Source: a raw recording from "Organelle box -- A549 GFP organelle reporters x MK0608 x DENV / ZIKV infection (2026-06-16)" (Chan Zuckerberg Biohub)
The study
Live human lung adenocarcinoma cells (A549), each well with one GFP organelle marker and one mCherry virus reporter, are filmed with or without dengue or Zika virus, and with the replication inhibitor MK-0608 or its solvent DMSO.

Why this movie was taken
It is one of 16 fields of well C3 (dengue virus plus DMSO). Other wells with this marker are uninfected or drug-treated. Nobody chose it for what it shows. Top left: GFP-G3BP1, a stress granule marker. Top right: label-free phase, one plane. Bottom left: mCherry pAL40, the dengue infection sensor; from general knowledge, such sensors are anchored in the endoplasmic reticulum and enter the nucleus once cut by the viral protease. Bottom right: merge, GFP green, mCherry magenta. Four frames, at 0, 6, 12 and 18 h after the first; filming began a few hours after virus was added, dose not given. 0.353 µm per pixel. GFP is a maximum projection that may not span the whole cell depth. Gamma is 0.7 and bright parts can saturate. Bleaching, drift and focus are uncorrected. Cells may move, divide or detach unseen between frames.

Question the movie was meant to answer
Do the distributions of G3BP1 and the sensor change over time in cells exposed to dengue virus, and if so, in which cells and how?

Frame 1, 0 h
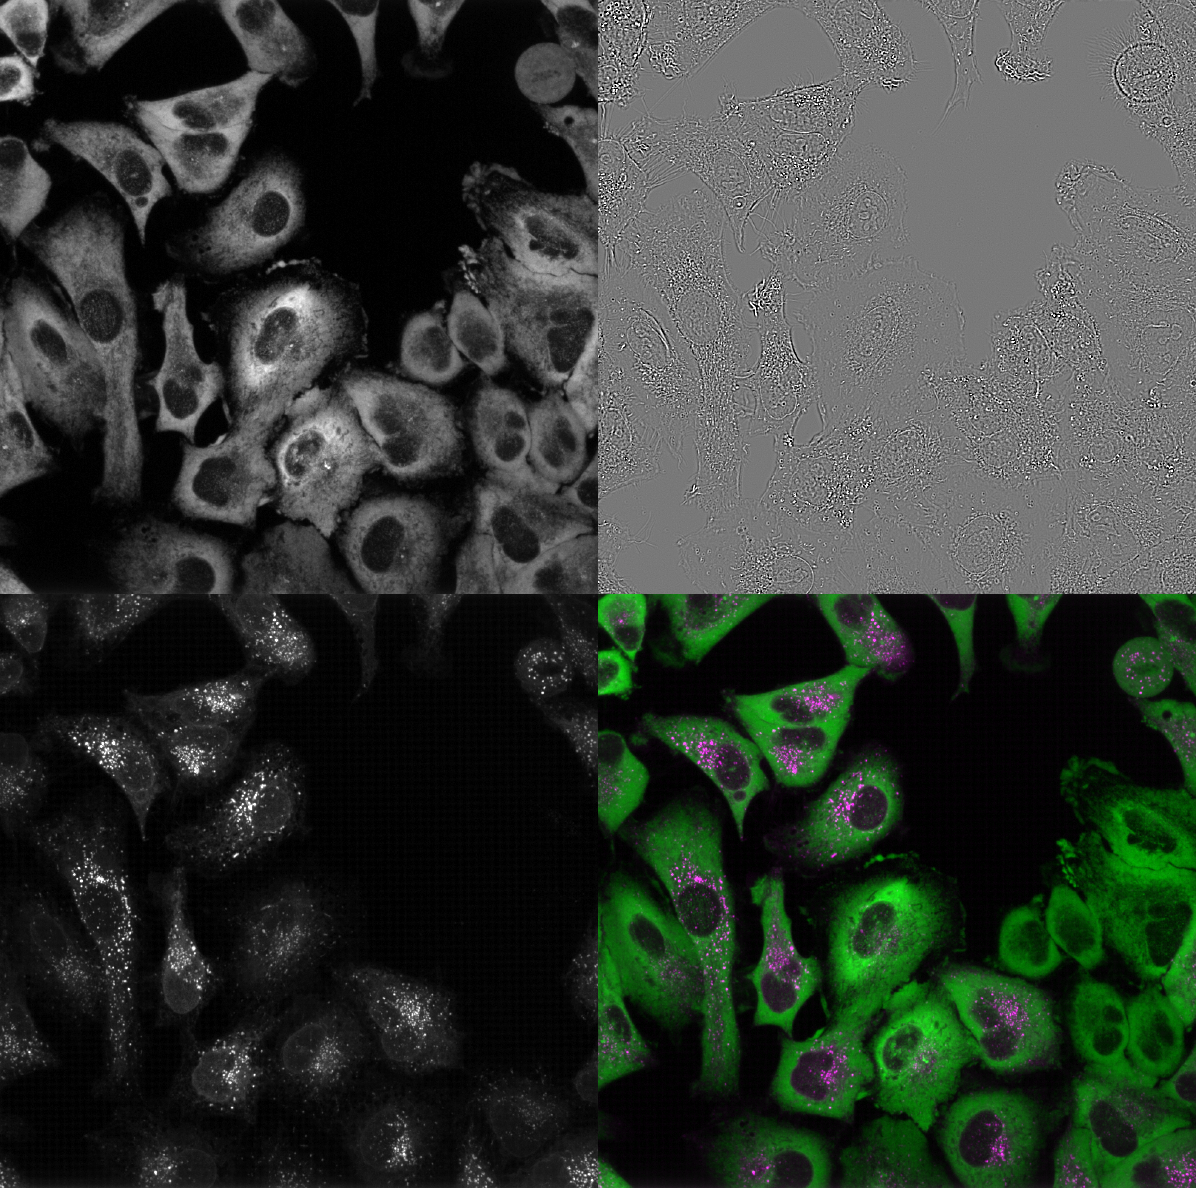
These A549 cells carry two reporters that read different sides of a dengue infection. G3BP1 is a cytosolic RNA-binding protein. In other work, when translation initiation stalls, freed mRNA and G3BP1 condense into stress granules, while flaviviruses often blunt that response. The sensor should sit on the endoplasmic reticulum, where dengue translates its polyprotein and replicates, until the viral protease cuts it and mCherry moves into the nucleus. DMSO leaves replication unblocked, so the movie asks whether cells reach that stage and whether G3BP1 condenses when they do.

At this point most cells look unstressed: G3BP1 is spread through the cytoplasm and largely kept out of the nucleus, without the scattered granules of a stress response. One cell in the lower cluster has a few bright G3BP1 patches beside its nucleus, which could be condensates or just thicker cytoplasm. The sensor lies mainly in perinuclear puncta, probably lysosomes or other compartments collecting mCherry, with faint reticular signal and nuclear rims. Most nuclei are dark; a few show a weak haze, too little to claim cleavage. Several cells carry almost no visible sensor, so they could be infected without reporting it. A rounded cell with a central chromosome-like band is probably in metaphase, so at least some cells are still cycling.

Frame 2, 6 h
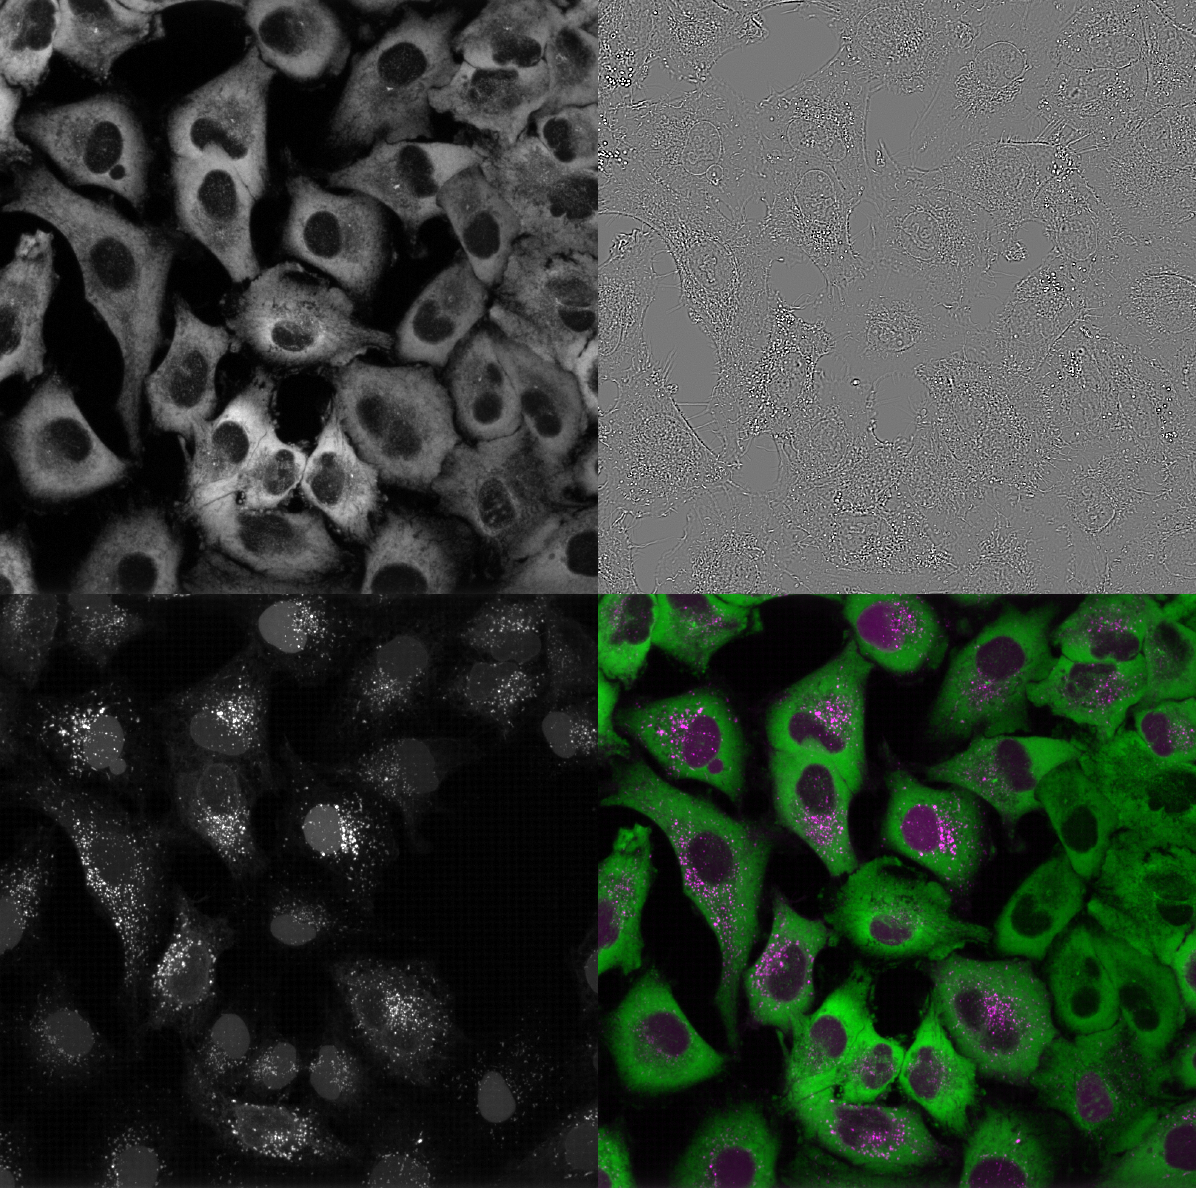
In many sensor-carrying cells, mCherry has now entered the nucleus, as expected if dengue has made enough NS2B-NS3 protease to cut the sensor off the ER. The clearest case is the cell with a small nuclear body beside its nucleus: both compartments were dark and both now hold mCherry. Their signal exceeds the diffuse cytoplasmic level, favouring active import or retention over simple leakage. The response is uneven. Several nuclei fill strongly, others only faintly, and the long cell on the left changes little, probably reflecting different infection timing, viral load or sensor level. The perinuclear puncta persist, so they don't track cleavage. Uninfected fields filmed in parallel also keep such puncta, but their nuclei stay dim, with rims and only weak haze, so the strong filling is not simply time in culture.

G3BP1 stays diffuse and cytoplasmic even in cells with the brightest nuclear sensor, so protease activity has not brought an obvious stress-granule response. The virus may be suppressing granules, or the cells may not have triggered them. Some cells in the lower cluster have brighter G3BP1, but it remains mostly smooth.

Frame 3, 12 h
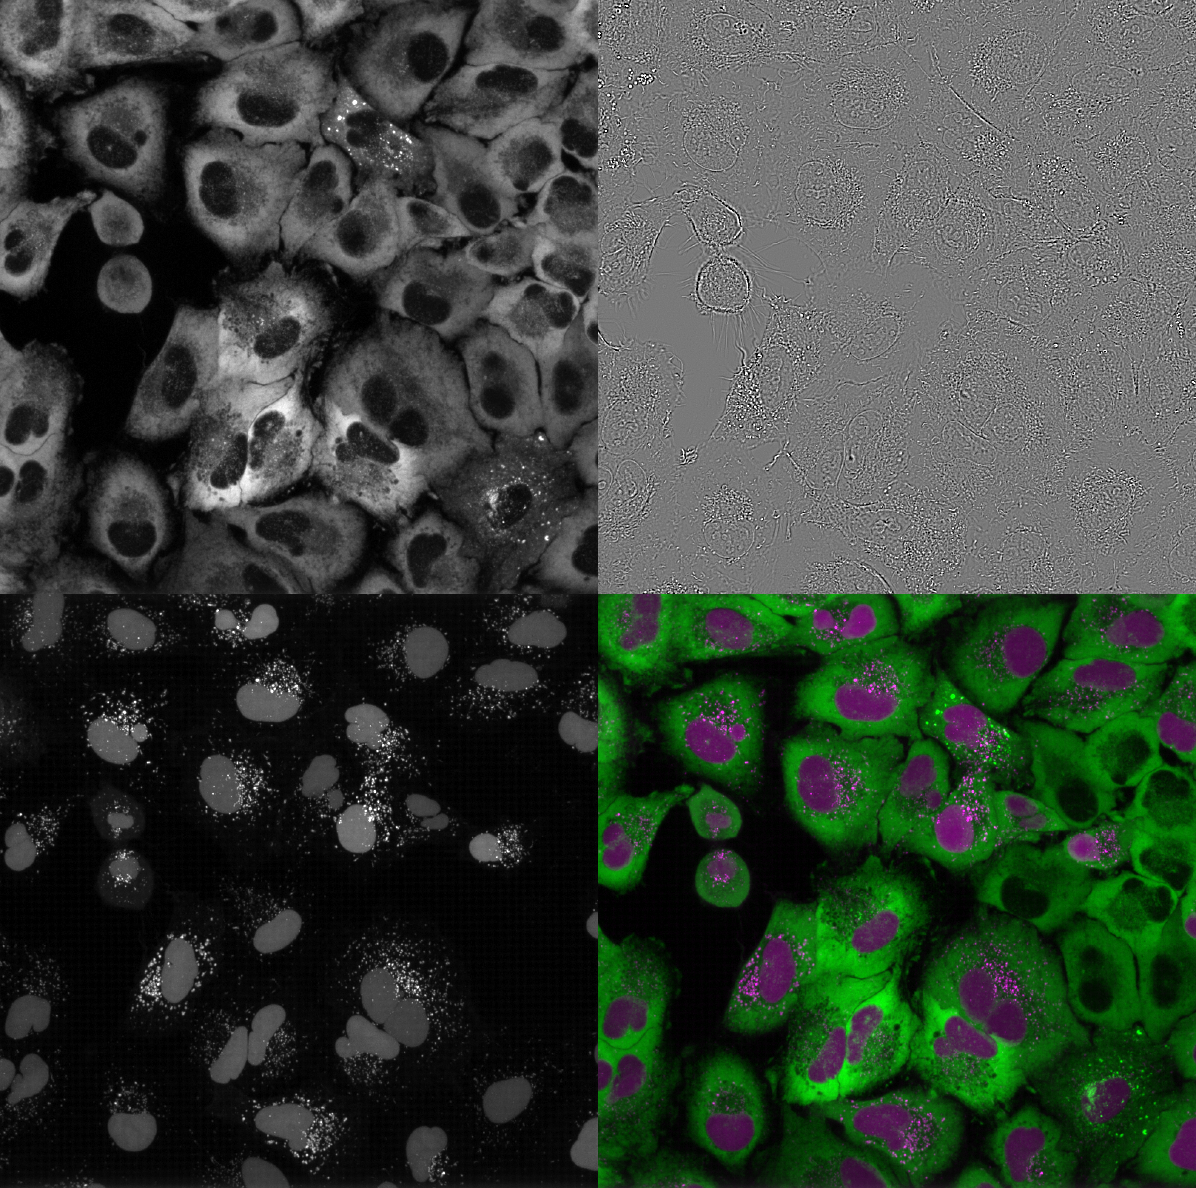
Dengue protease activity has probably now reached almost every cell with readable sensor: nuclei that were faint at 6 h are filled with mCherry, while diffuse cytoplasmic signal is low. This looks like cells catching up at different times. Sensor-poor cells on the right stay dark and remain uninformative.

Two cells now show G3BP1 condensed into scattered bright granules, separate from most sensor puncta and set in dim cytoplasm, consistent with recruitment from the soluble pool. Both have nuclear sensor. The lower one, which also has a brighter patch against its nucleus, is probably the cell that already had nuclear sensor and largely smooth G3BP1 at 6 h, so condensation came later there. Translation arrest through PKR could drive this; in A549 cells infected with dengue 4, PKR-dependent eIF2α phosphorylation also comes late (PMC10653888). Most sensor-positive cells remain smooth, so cleavage alone doesn't predict granules.

In the bright lower cluster, G3BP1 is thinned in mottled perinuclear zones, possibly vacuoles or remodelled ER. Two rounded cells are probably new daughters of the long cell. Their small nuclei already hold about as much mCherry as many neighbours, roughly five times their own cytoplasm and more than the parent had at 6 h, so sensor was probably cut in this lineage around the time it divided. Their cytoplasm still keeps more mCherry than neighbours', which fits re-import not yet finished after mitosis. G3BP1 is again lower in their nuclei.

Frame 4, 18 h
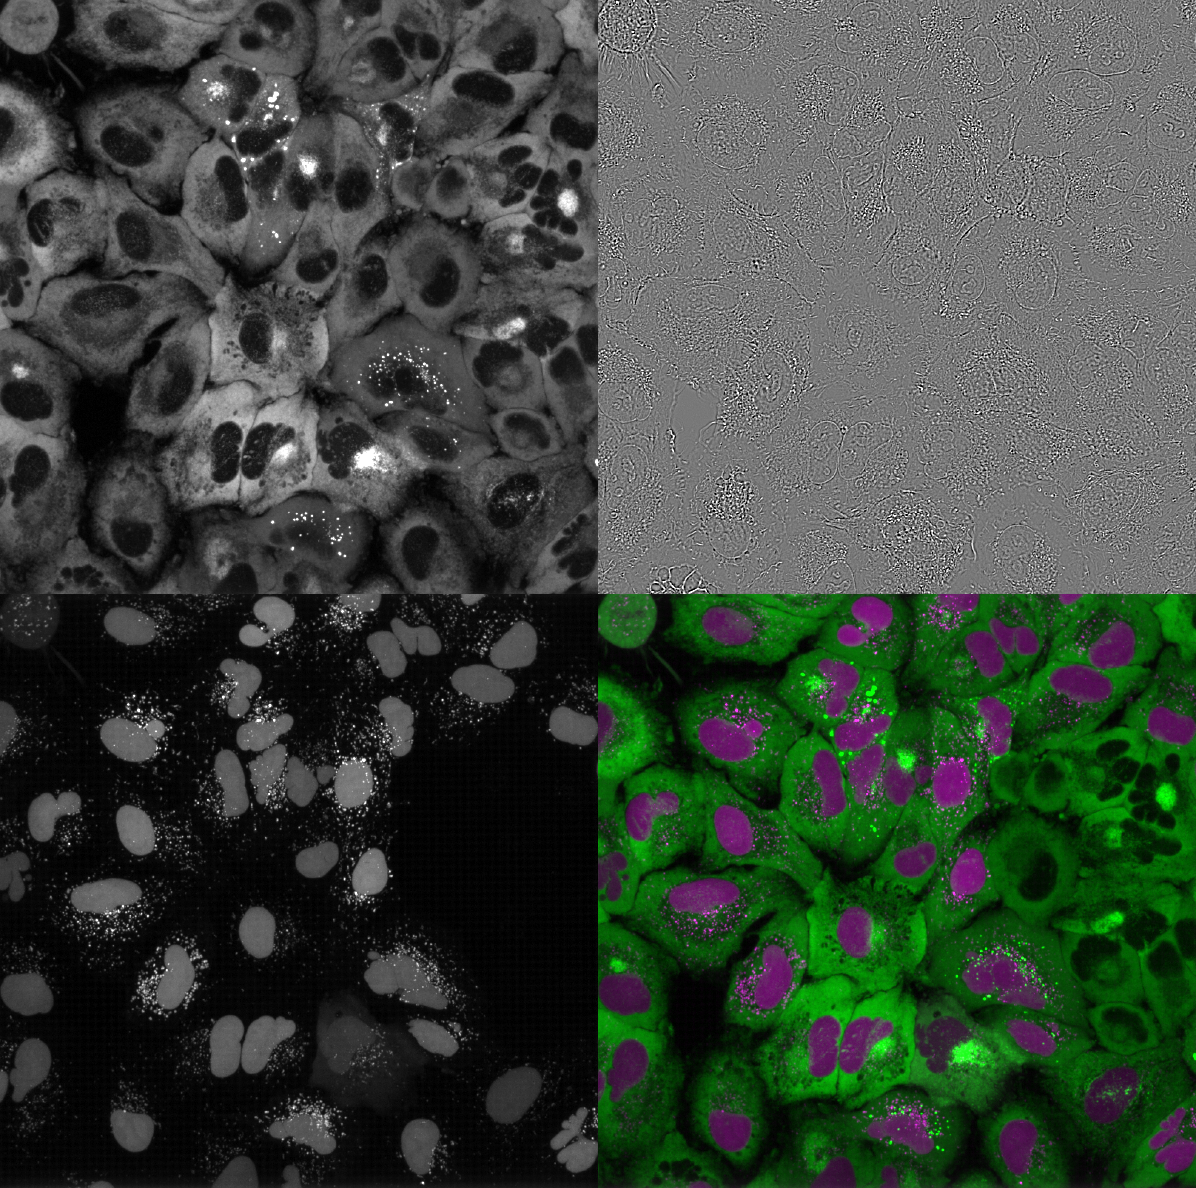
G3BP1 condensation has spread, and it now takes two forms. The large multinucleate cell and a bottom cell, both with nuclear sensor and smooth G3BP1 at 12 h, now hold scattered granules, again after cleavage. Other cells gather G3BP1 into one fuzzy clump in the hollow of an indented nucleus, and at least one upper cell has clump and granules together, so the forms are not exclusive. In one lower cell the clump fills part of the zone where G3BP1 was thinned at 12 h. Recruitment to perinuclear replication membranes would fit: Zika gathers ER and dsRNA there (PMC10754076). Aggregates remain possible. Several sensor-poor cells also have clumps, which uninfected fields lack, so they are probably infected too; their lobed nuclei are no clue, because uninfected A549 cells have them. The granular cell at lower right has lost most of its scattered granules, suggesting they can dissolve.

That lower clump-bearing cell, with a filled nucleus at 12 h, now has mCherry throughout its cytoplasm. Its nuclear level has about halved and its cytoplasm brightened several-fold, while the total changed little, so existing mCherry probably moved out. G3BP1 remains excluded, favouring failed nuclear import or retention over envelope rupture; dengue protease can degrade nucleoporins (PMC7354628).

The rounded pair has probably respread, with bright nuclei and cleared cytoplasm, supporting re-sorting after mitosis. At the field edge a rounded cell, probably in metaphase, has smooth mCherry that its chromosome band no longer excludes, unlike the metaphase cell at 0 h. Its sensor has probably been cut, so such cells can still enter mitosis.

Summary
Dengue's protease and the host's RNA-binding response are read here in the same A549 cells. The sensor should sit on the ER until NS2B-NS3 frees its mCherry to enter the nucleus, while soluble G3BP1 condenses when translation stalls or its RNA partners change. At 0 h most nuclei lacked appreciable mCherry and G3BP1 was largely smooth and cytoplasmic. By 6 h many nuclei had filled unevenly, without clear granules. By 12 h nearly every cell with readable sensor had nuclear mCherry, and two of them held scattered G3BP1 granules. By 18 h more cells had granules, and others gathered G3BP1 into a single clump beside the nucleus. Nuclear sensor therefore generally preceded condensation, probably by hours, and many sensor-positive cells never visibly condensed G3BP1. Suppression by the virus could explain that delay, but so could a late trigger: in A549 cells infected with dengue 4, eIF2α phosphorylation rises after 12 h and peaks near 24 h (PMC10653888). Perinuclear mCherry puncta persisted throughout and did not report cleavage; uninfected cells have them too. Cells were still dividing, probably including some whose sensor had been cut.

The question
Both distributions changed. The sensor moved into nuclei of many sensor-carrying cells at 6 h and nearly all by 12 h; sensor-poor cells, mainly on the right, cannot be scored. G3BP1 changed later and in a minority: two granular cells at 12 h, then more cells with granules or juxtanuclear clumps at 18 h, including some sensor-poor ones. The controls point to dengue. In three uninfected fields nuclei stayed dim and no comparable granules or large clumps appeared through 18 h. A second field of this well repeated filling, granules and clumps in the same order. In one infected MK-0608 field, strong filling came mainly by 18 h, with granules in two cells and no clear clumps, so the drug seems to delay both changes rather than abolish them. These are few fields from one well per condition, and six-hour gaps hide exact order and short-lived granules.

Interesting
First, G3BP1 forms scattered granules in some cells, one fuzzy juxtanuclear clump in others, and both in at least one. The clumps could be replication-site recruitment, aggregates or merged granules. Zika replication membranes gather beside the nucleus (PMC10754076), and G3BP1 is found in Zika replication complexes (PMC6613768); dengue-infected Huh7 cells, in contrast, made no detectable stress granules (PMC5225315). Staining for dsRNA, NS3, eIF3 and poly(A) RNA, plus cycloheximide, which dissolves classical stress granules, would separate these.

Second, indented or multilobed nuclei are not by themselves a sign of infection, because uninfected A549 cells also have them. What is particular to infection in these fields is the large G3BP1 clump in the hollow. Whether swollen membranes there deepen the indentation needs lamin and ER labels with faster imaging in all wells.

Third, one clump-bearing cell lost much of its nuclear mCherry enrichment between 12 and 18 h while its total signal changed little. Failed import or retention is likeliest, and dengue protease can degrade nucleoporins (PMC7354628); G3BP1 exclusion weakens, but does not exclude, envelope rupture, because large RNA complexes might stay out. An independent NLS reporter and nucleoporin staining would help. The rounded pair at 12 h had nuclei far brighter than their probable parent at 6 h, so cleavage there rose around division, and their brighter cytoplasm fits unfinished re-import.

